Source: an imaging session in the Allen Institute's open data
# Inhibitory neurons in visual cortex build up during a long wait, and a rewarded change resets them

A mouse watches a motionless pattern of stripes, waiting for it to turn. It keeps licking too early, and each early lick postpones the turn. Nothing on the screen changes, yet after fifteen seconds or so about half of the inhibitory neurons recorded in its primary visual cortex often climb together to a high plateau. Then the stripes turn, the mouse gets its water, and within about a second the plateau collapses.

In these cells that slow swing was larger than the average visual response. With running allowed for, it was twice as strong in the upper 200 µm of cortex as below. Deeper inhibitory cells had more to say about the screen. The mouse also gave up a little past halfway, so the same cells can be compared at work and at rest. Their response to a turn was largest at the end, when the mouse no longer answered.

## The circuit and the experiment

Cortical inhibition comes from several families of cells. Parvalbumin (PV) cells follow local excitation closely and restrain the cell bodies of excitatory neurons. Somatostatin (SST) cells inhibit their dendrites. VIP cells, commonest in the upper layers, mainly inhibit SST cells and are inhibited by them in return. Layer 1 holds further types that receive long-range and neuromodulatory input. More activity among inhibitory cells therefore need not mean more inhibition of excitatory cells.

Here all these families were targeted with the calcium indicator jGCaMP8s, in one female mouse aged three and a half months. Eight planes, 30 to 290 µm deep and 400 µm wide, were imaged about 11 times a second for an hour. They yielded 354 stable cell bodies, counting cells seen in two planes once. The cells' families are unknown, so every identity suggested below is a guess. Activity is given as ΔF/F, the rise in fluorescence as a percentage of a cell's baseline. No pupil or eye record was available.

The task was an early stage of change-detection training. A stationary grating stayed on the screen and now and then rotated by a quarter turn, 281 times in all. A lick within a second earned water; the first five changes and ten late ones brought it free. For the first 36 minutes, called "work" below, the mouse caught 124 of 130 changes, typically in 0.46 s. It was impulsive: it cut short 71% of trials by licking early and licked at 9 of 21 sham changes. Waits between changes stretched from 7 to 52 s.

After about 1.3 ml of water it quit, catching only 8 of the remaining 136 changes. It sprinted in bouts, then mostly sat still. It could still see the changes: at 22 unanswered ones that came while it was running, it braked briefly from 19 to 8 cm/s on average.

## The long wait

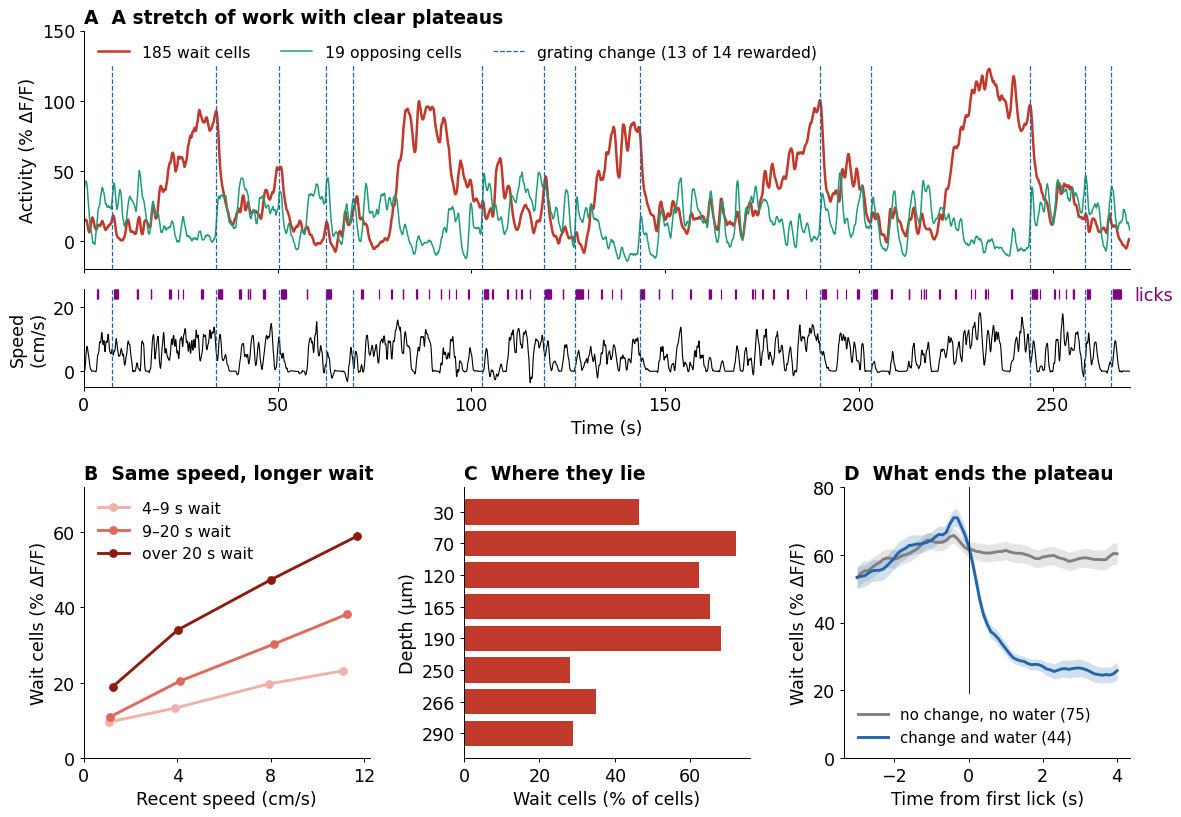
*A: group averages during a stretch chosen for its clear plateaus. B: wait cells at matched running speeds. C: their share of each plane. D: their activity around licks made during a plateau, with the number of licks in brackets. Shading in all figures is the standard error across events.*

**At least half of the cells grow more active as the wait lengthens.** During work, 185 of the 354 cells (52%) clearly rose with the time since the last reward, beyond what running and licking explained; a more lenient count gives two-thirds. These 185 "wait cells" made up 64% of the cells at 30–190 µm and 31% of those at 250–290 µm. Deep cells also rose, but more of their rise came with running. In the 34 waits that lasted at least 20 s, wait cells averaged 16% ΔF/F at 4–9 s and 35% at 15–20 s. The same cells did this in separate halves of the waits (correlation across cells 0.87).

Running is the obvious rival, because it excites many inhibitory cells in this area (Pakan et al., 2016, eLife) and the mouse sped up as it waited. Running and licking accounted for roughly 30% of the rise. But at the same speed of 8 cm/s, wait cells stood at 20% ΔF/F early in a wait and 47% after more than 20 s. The effect of waiting was smaller when the mouse was nearly still. It held whether the glow of the surrounding tissue was subtracted in full or not at all.

The cells make a poor clock. Single waits often showed a low period followed by a climb over a few seconds. A plateau, meaning at least 2 s above 50% ΔF/F, appeared in 20 of the 34 long waits. It began at a median of 15 s, with the middle half of onsets between 13 and 24 s. About a quarter of plateaus faded before any change came. Elapsed time explained only 18% of the variance in the group's activity. The build-up was weak in the first twelve minutes and, slow drift aside, its level did not predict how fast the mouse answered the next change.

These cells seem to enter a state that becomes more likely as the wait goes on. One guess is mounting arousal or effort, delivered by acetylcholine or noradrenaline to VIP and layer 1 cells. VIP cells are known to ramp up between familiar images, and further when one is omitted, in later stages of this task (Garrett et al., 2020, eLife). The build-up here is far slower and needs no stimulus rhythm. Another possibility is slow release from suppression as the response to the grating adapts. This session cannot decide, because time without water was also time with the same grating. The build-up came mostly after 10 s, and few waits lasted that long once the mouse quit. In the longest, wait cells tended to rise about half as much as during work.

**A rewarded change ends the plateau, and a lick alone does not.** When wait cells were already high, a change followed by a lick and water took them from 65% to 27% ΔF/F (44 occasions). Most of the fall came within a second. A fruitless lick at the unchanged grating, preceded by the same sharp braking, left them nearly where they were, at 63% before and 59% after (75 occasions). The pause for drinking cannot be the whole cause, since the fall was about as deep on the 20 occasions when the mouse promptly ran on.

The contrast does not depend on picking out wait cells or high starting points. The upper cells as a whole fell from 26% to 13% ΔF/F after rewarded licks and edged up from 23% to 25% after fruitless ones. Across all depths, 255 cells were less active in the seconds after a reward than before the change, and only 23 were more active.

Water may not be essential. On 23 unrewarded changes during running, mostly after the mouse quit, wait cells fell from 74% to 52% ΔF/F, more than its slowing explained. The new image probably starts the reset, and drinking or the end of the wait deepens it. High-contrast gratings are known to suppress many VIP cells (Millman et al., 2020, eLife). Reward, on the other hand, excited most VIP cells across the cortex of mice learning an auditory task (Szadai et al., 2022, eLife). Lasting excitation after reward was the exception here, although a brief reward response could be hidden in the visual one.

**A small group moves the opposite way.** Nineteen cells (5%), scattered through all eight planes, declined as the wait lengthened. At 8 cm/s they fell from 32% ΔF/F early in a wait to 15% late. Like the wait cells, they were excited by running. Yet within periods of running during work, the two groups see-sawed, with a correlation of −0.59. Their response to a change was about twice that of wait cells, and 12 of the 19 preferred one orientation.

This is the pattern expected if visually driven SST cells and state-driven VIP cells inhibit one another. Such a loop could also turn a gradual input into a fairly sudden plateau, and let a new image tip the balance back. The evidence is modest. Without allowing for speed, the group's decline across long waits was not significant (23% to 18% ΔF/F, p = 0.08). After the mouse quit, starts and stops of running dominated both groups, and they rose and fell together (correlation +0.50).

## The burst at each change

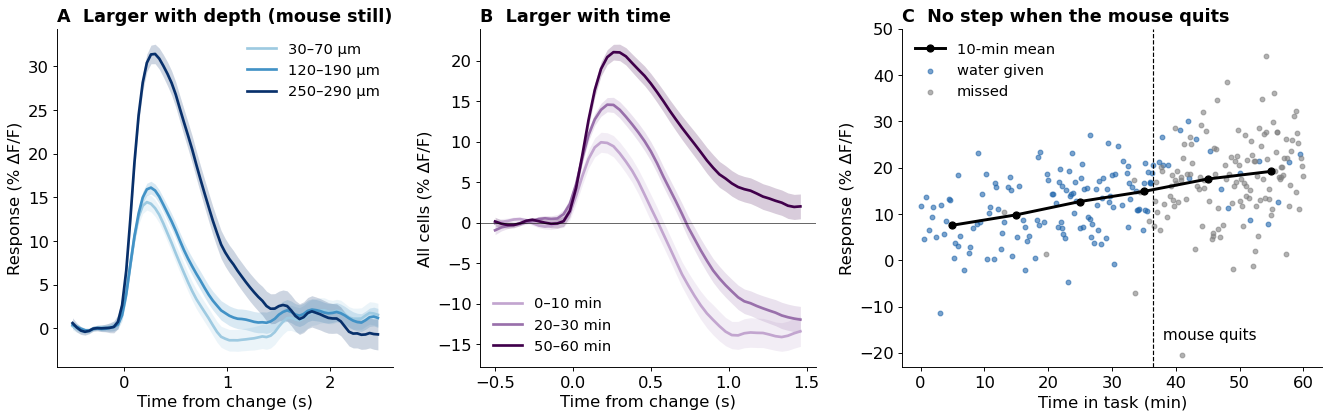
*A: responses to 86 changes, all after the mouse quit, during which it neither moved nor licked. B: the average of all cells at three times in the hour; the undershoot during work is the reset described above. C: the response to each change, averaged over 0.1–0.5 s.*

**Most cells answer a change, and deep cells answer twice as strongly.** A change excited 323 cells (91%) and suppressed 7. Sham changes drove none. The burst peaked at about 0.25 s and had halved by 0.7 s. It needed no movement or water. With the mouse still, it peaked at about 15% ΔF/F in the upper planes and just over 30% at 250–290 µm. The stronger a cell's build-up during waits, the weaker its burst tended to be (rank correlation −0.45), and this also held within each depth range.

The deep cells lie near the layer that receives most thalamic input, and they probably include many PV cells, which pool the excitation around them. The figure of 91% may be generous, since surrounding fibres also lit up. Subtracting their glow in full left 74% of cells excited, and only about half of those at 30–70 µm.

The 24 cells without a burst, 15 of them in the top two planes, all followed waiting or running, like nearly all the others.

**The burst grows through the hour.** Repetition might be expected to wear the response down. Instead it rose from 7.6% ΔF/F in the first ten minutes to 19.2% in the last ten, increasing in every ten-minute block. It ended larger in 91% of cells. Meanwhile the mouse's reactions slowed, from 0.41 s at the start to 0.61 s near the end of work, and then ceased. Quitting itself left no clear step: the burst averaged 14% in the five minutes before and 16% in the five minutes after.

Part of the growth reflects the reset, which cuts into the burst during work. Probably for the same reason, a change after more than 25 s gave a smaller response than one after 6–9 s (8% against 14%). But the hour-long growth survived allowance for preceding activity, viewing time and speed. It was present, at 1.6-fold, in the first 0.2 s of the response, and it was nearly twofold in cells other than wait cells.

Optical drift is an unlikely full explanation. Focus moved by 3–9 µm and raw brightness between changes rose by 14%, while the raw response nearly tripled. One guess is that, as thirst fades, the cortex slides toward a state in which a sudden input recruits a larger and more synchronous volley. A slow change in pupil or eyelid could also contribute. In either case, a large inhibitory response did not mark a mouse that was about to act.

## What remains after the burst

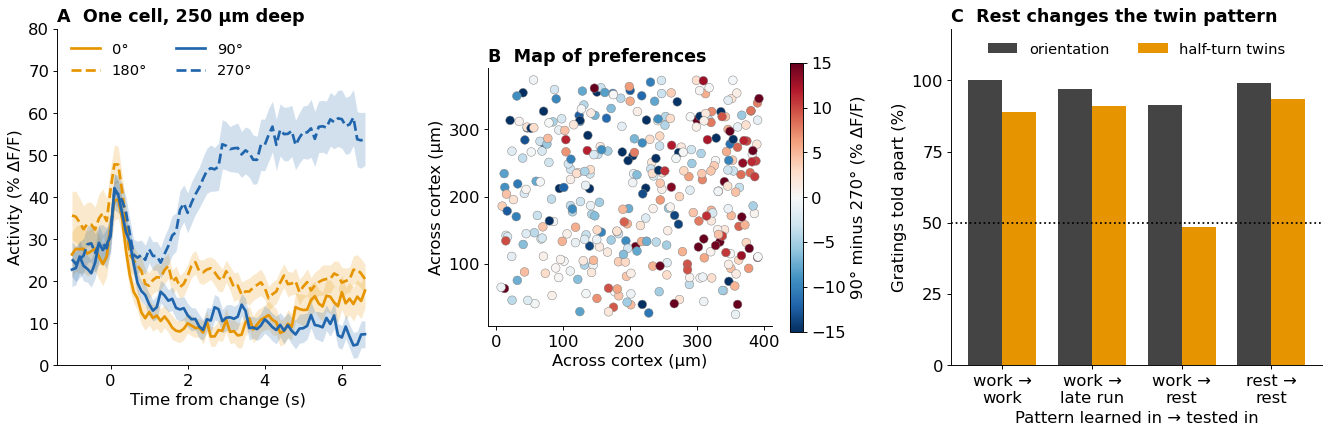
*A: a strongly selective cell bursts for all four gratings, then stays active for one. B: each cell's sustained preference between two gratings of the same orientation, with all depths overlaid. C: how well the activity pattern from one state identifies gratings on other trials; the dotted line is chance.*

**The cells keep reporting the grating, including differences beyond its orientation.** In the still mouse, average activity was back within about 1% ΔF/F of its earlier level by 1.5–4 s after a change. Under that flat average, individual cells had settled at new levels. Between 2 and 6.5 s, 155 cells (44%) distinguished the two orientations, typically by 9% ΔF/F. Their share rose from 23% at 30–70 µm to 61% at 250–290 µm.

There were four gratings, because each orientation came in two versions half a turn apart. These twins have stripes running the same way, yet 138 cells (39%) distinguished at least one pair. The population pattern at 4–6.5 s identified which of the four was showing on 90% of held-out trials, against 76% for the much briefer burst. Running speed alone gave 27%. The pattern still identified the grating on 82% of the 71 trials that lasted to 15 s.

A half turn probably moves the light and dark bars to different places, so these cells would be reporting which bar or edge covers their patch of the visual field. In support, preference between one pair of twins changed gradually across the cortex (correlation with position 0.37), as the map of visual space would predict. The other pair showed no such gradient, and neither did orientation preference.

**Rest changes the pattern for the twins and spares the pattern for orientation.** The pattern that signalled orientation during work still gave the right answer on 91% of trials at rest. The pattern that separated the twins, 89% correct during work, dropped to 48% at rest, which is chance. The information was still there, since a pattern learned at rest separated the twins on 94% of other resting trials. The working pattern still succeeded during the late bouts of running (91% of 33 trials), but these mostly preceded the resting trials, so slow drift may contribute. Stillness itself seems to matter: even during work, accuracy fell from 94% while the mouse moved to 75% when it halted.

The simplest guess is that the eyes sit in a different position at rest. A shift of gaze would move the bars across the receptive fields and leave their orientation unchanged. Without an eye record, a change in how the cortex weights its inputs is equally open.

## Cells that come on at rest

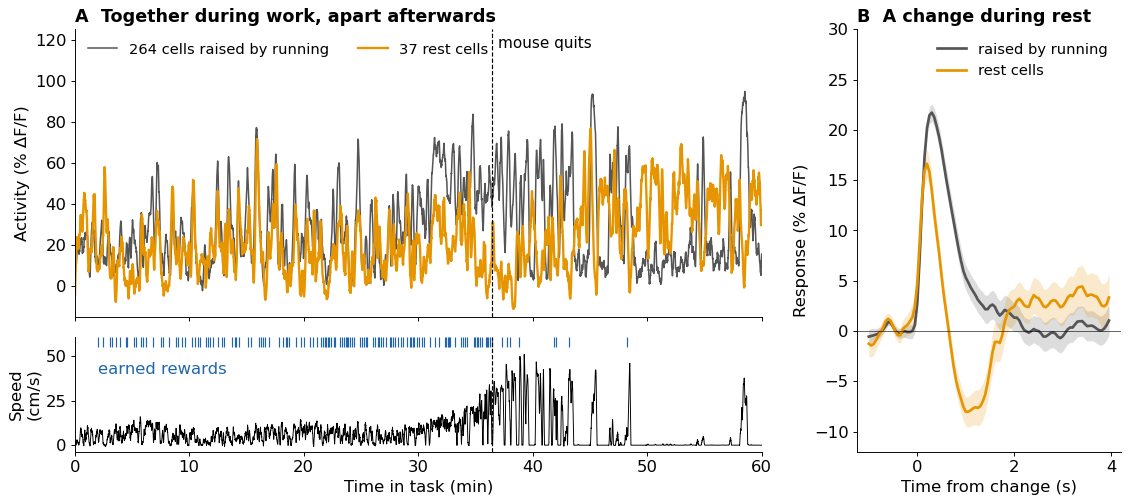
*A: two groups of cells across the hour, above running speed and earned rewards. B: their responses to a change while the mouse sits still.*

**One cell in ten comes on slowly as the mouse sits still.** After the mouse quit, running raised the activity of 264 cells (75%), typically by 45% ΔF/F. Thirty-seven cells (10%) did the reverse, averaging 40% ΔF/F in stillness and 7% in fast running. Thirty-four of these "rest cells" lay at 190 µm or above, 22 of them in the planes at 70 and 120 µm. The preference held across separate parts of the late period. Their raw fluorescence fell by 11% during running while the tissue around them brightened by 5%, which argues against a general movement artefact.

They climbed from about 18% ΔF/F in the first 2 s of a halt to 25% at 4–8 s and 46% beyond 20 s. They started up the same slope during work, but those halts rarely lasted 5 s. During work they therefore mostly rose and fell with the majority (correlation +0.49), and 21 of them were wait cells. Afterwards the correlation was −0.35, although it stayed near +0.5 within bouts of running. Long halts and faster running (about 34 against 13 cm/s) probably explain the reversal, without any signal of lost interest.

They also had a distinctive visual response, which played no part in defining them. A short burst gave way to a dip 8% ΔF/F below baseline at 1 s, and recovery by 2 s. The dip suggests that they receive delayed inhibition from the cells that a change excites, and the same inhibition might hold them down during sprints. Work that combined imaging with gene expression found several rest-preferring types in this area, including a neurogliaform subtype, a layer 1 VIP type and PV basket cells (Bugeon et al., 2022, Nature). The shallow position of these cells makes the first two the better candidates.

## What this suggests

In this mouse, inhibitory cells carried three signals with different time courses. A widespread burst of under a second marked that the image had changed. A lasting pattern, strongest in the deeper cells, described the image. A slow swing, strongest in the upper cells, grew with the time since the last rewarded change.

If the wait cells are largely VIP cells and their opponents SST cells, a long wait would gradually free the dendrites of excitatory neurons from inhibition, and a rewarded change would restore it. That is a hypothesis from one hour in one animal, with no excitatory cells recorded. If effort drives the plateau, it should come with a widening pupil and end when water is given without a change. If adaptation drives it, it should also appear without a task.

